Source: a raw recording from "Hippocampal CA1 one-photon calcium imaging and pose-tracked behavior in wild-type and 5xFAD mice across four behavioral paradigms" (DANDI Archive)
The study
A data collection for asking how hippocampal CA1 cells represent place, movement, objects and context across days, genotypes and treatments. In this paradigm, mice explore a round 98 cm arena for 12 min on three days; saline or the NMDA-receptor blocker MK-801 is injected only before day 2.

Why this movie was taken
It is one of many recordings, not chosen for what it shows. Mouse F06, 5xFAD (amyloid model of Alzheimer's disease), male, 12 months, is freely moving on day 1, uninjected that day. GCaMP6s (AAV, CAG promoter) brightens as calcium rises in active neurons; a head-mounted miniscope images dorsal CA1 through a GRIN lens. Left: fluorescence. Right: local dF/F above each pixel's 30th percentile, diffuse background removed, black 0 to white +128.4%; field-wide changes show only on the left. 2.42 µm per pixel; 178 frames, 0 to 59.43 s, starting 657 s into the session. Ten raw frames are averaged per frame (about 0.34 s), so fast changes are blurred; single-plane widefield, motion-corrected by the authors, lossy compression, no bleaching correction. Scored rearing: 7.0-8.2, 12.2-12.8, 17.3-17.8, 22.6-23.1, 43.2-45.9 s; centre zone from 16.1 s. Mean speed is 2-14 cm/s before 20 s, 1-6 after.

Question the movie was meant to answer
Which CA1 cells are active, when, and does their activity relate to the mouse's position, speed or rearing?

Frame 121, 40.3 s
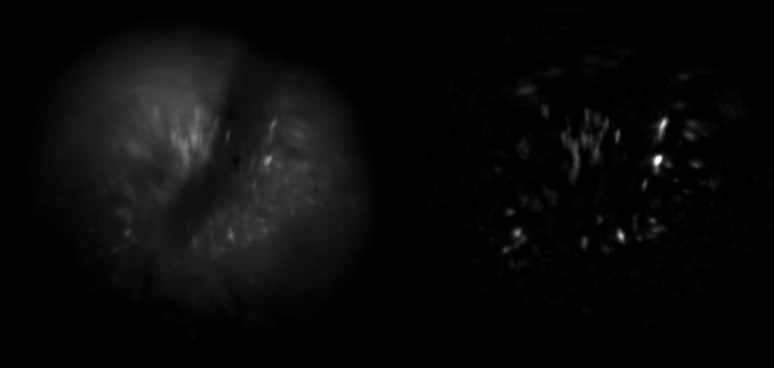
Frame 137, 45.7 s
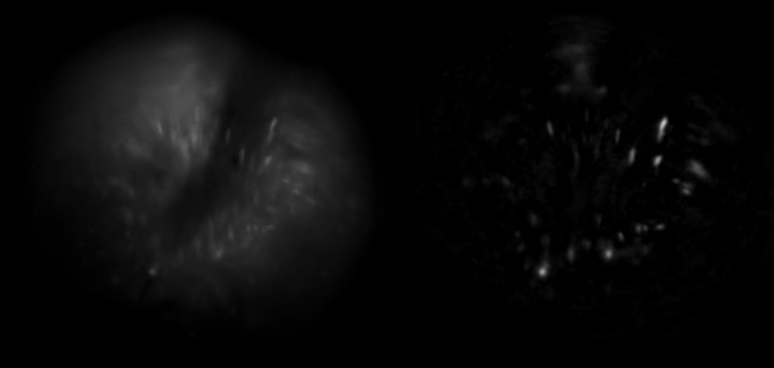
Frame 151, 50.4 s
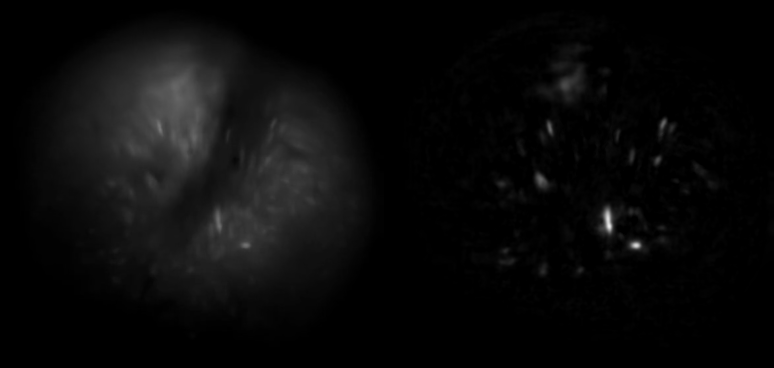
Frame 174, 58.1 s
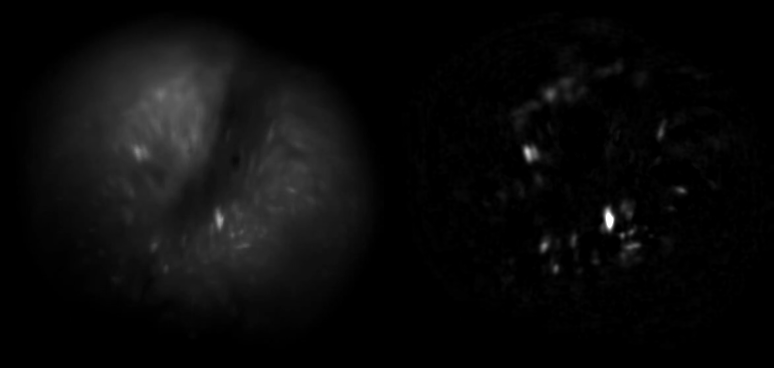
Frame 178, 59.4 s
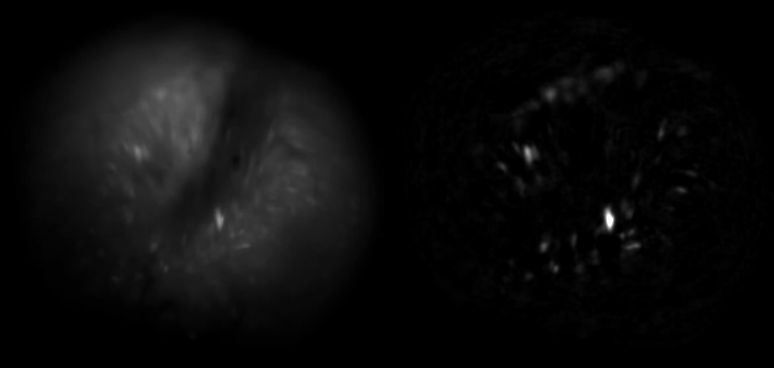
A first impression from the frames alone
The second diffuse event approaches the old surge site, then becomes an arc around it. Frames: a diffuse patch enters from 44.0 s and advances toward the former surge. From 55.4 s it extends away from the vessel, so that by 57-59 s an arc borders the old surge region, which stays dark. Inference: recently surged tissue may be refractory (depleted transmitter, after-hyperpolarization or raised inhibition), so a second slow event travels around it. The notes describe the arc but not this avoidance. Background subtraction could also leave only the rim of a broader glow, and two events are a small sample.

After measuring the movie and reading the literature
Later glow skirts a former calcium surge site
After one large local calcium surge in a mouse's hippocampus, a fainter glow later lit the tissue beside the surge site more than the site itself, but in another recording of the same mouse a second surge spread straight through tissue that had surged about 14 seconds earlier, so avoidance of spent tissue is not established.

Against a firm answer first: this is one glow after one surge, the whole-session test of recruitment against time since the last surge cannot be run on these clips, and no electrical recording exists, so every mechanism is untested.

What is seen. A patch about 130 by 190 µm surges, peaks at frame 72 and returns to its earlier level by frame 126. From frame 132 a faint glow appears above it, jumps nearer at frame 140 and then stays put, so it does not steadily advance. At frames 167-172 a partial crescent brightens up-left and left of the old site. In raw fluorescence the border gains about 13 grey levels and the core about 7. The excess, 7.0, is larger than in any pre-surge frame (at most 3.0), and only 1.9% of displaced shapes match it. So the crescent is local and real.

What the display adds. The right panel subtracts broad changes and shows the core as almost black, although raw signal there rises to its pre-surge level. Averaging ten frames cannot make a crescent lasting seconds. A single blurred plane cannot separate depth, scatter or focus. The clip ends while the crescent is still bright, so its later course is unknown.

Does recent surging repel later events? Two movies have overlapping surges. In the same mouse a second, stronger surge re-enters 64-88% of the first footprint, depending on threshold, a median 14 s later. In the wild-type mouse the result is mixed: 61% at a low threshold, 13% at a high one, and the hardest-hit tissue responds less. The clear counterexample had a weaker first surge. Absolute refractoriness is thus unlikely; a graded one is not excluded. A weaker crescent of spots already present before the surge, at frames 29-44, suggests that the layout of active cells gives part of the shape, though the match is moderate (r at most 0.44).

Cell-scale fluctuation in the core falls to 0.60 after the surge, but to 0.71 with a later baseline, when 13.8% of control patches fall as low. After two surges in the same mouse's other session it is 0.61 and 0.62; in the wild-type mouse 0.83, no different from controls. That is 3 of 4 surges but 1 of 2 mice, and I treat it as a lead.

The nearest known result is Ca2+ microwaves after viral GCaMP; suppression of firing after an intense CA1 calcium wave is also known, in evoked seizures. The record mentions none of this in the text returned. I judge the crescent real, the dark core partly display, and the avoidance explanation unsupported.

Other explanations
1) Refractory tissue deflects a slow event (first reader), about 15%. For: border excess 7.0 grey levels over core, rare in displaced shapes (1.9%); less cell-scale fluctuation in the core (0.60-0.71); in F34 strong re-entry is limited (13% at threshold 0.8; second peak 0.34 where the first was 1.4-3.0 against 0.48 at 0.4-0.9). Against: the core rises at the same step; in the same mouse a second surge re-enters 64-88% of the first footprint, median gap 14.1 s, with peak 1.07 in the overlap against 0.80 outside; here the arc comes about 33 s after the surge peak. Limits: that first surge was weaker (1.04 against 2.93), the second event was itself a strong surge while this glow is weak, and one pair cannot settle it.
2) Weak second surge-like event in neighbouring tissue that did not recruit the core for anatomical reasons, about 15%. For: slow, diffuse. Against: the detector that finds surges did not find it at 0.3 local dF/F.
3) Background-subtraction rim only, about 5%. For: it hollows the surge into a ring and hides the core's rise. Against: excess present in raw data.
4) Focus or tilt change, about 5%. For: field-wide steps at frames 139-142 and 168-171, patch onset during rearing. Against: lateral shift 0.1 px or less at the steps. Axial movement cannot be tested with one plane.

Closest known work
Nearest: PMC11265795 (opened, passages): Ca2+ microwaves in CA1/CA3 after AAV-synapsin GCaMP, 200-300 µm, 5-25 µm/s, plateau-like, also in an APP/PS1 line. Same: local slow surges after undiluted-strength AAV. Differs: two-photon, synapsin not CAG; the passages read report no deflection of a later event. What is left as new: only one later glow beside one surge site, plus the same-site re-entry at 14 s; neither is more than a single case.
PMC7490395 (opened, passages): kindled seizures, CA1 calcium wave, suppressed firing, recovery. Same idea as post-surge quieting; differs in being electrically evoked and field-wide.
PMC4770289 (opened, passages): spreading calcium wave after kainate, one-photon, freely moving; drug-induced, global.
PMC12405281 (opened, passages): 5xFAD CA1 miniscope; no such surges in passages read.
PMC3948616 (not opened): model of travelling waves with refractoriness. PMC10998915 (not opened): GCaMP6s in dentate and seizures.

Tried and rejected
Lateral motion as cause of the steps. A whole-field step alone. A pure right-panel artefact. Smooth travel of the patch. Quieting as a firm result: rejected as firm, because it weakens to 0.71 with the later baseline (13.8% of controls as low), the control patches overlap one another, the main-movie comparison matched for earlier activity (0 of 953 and 0 of 821 as low) uses the same overlapping patches, and F34 shows none (38% of controls as low). In rec_16239726 1.2% and 8.0% of matched patches fall as low. Claiming free re-entry in F34: rejected, it depends on threshold.

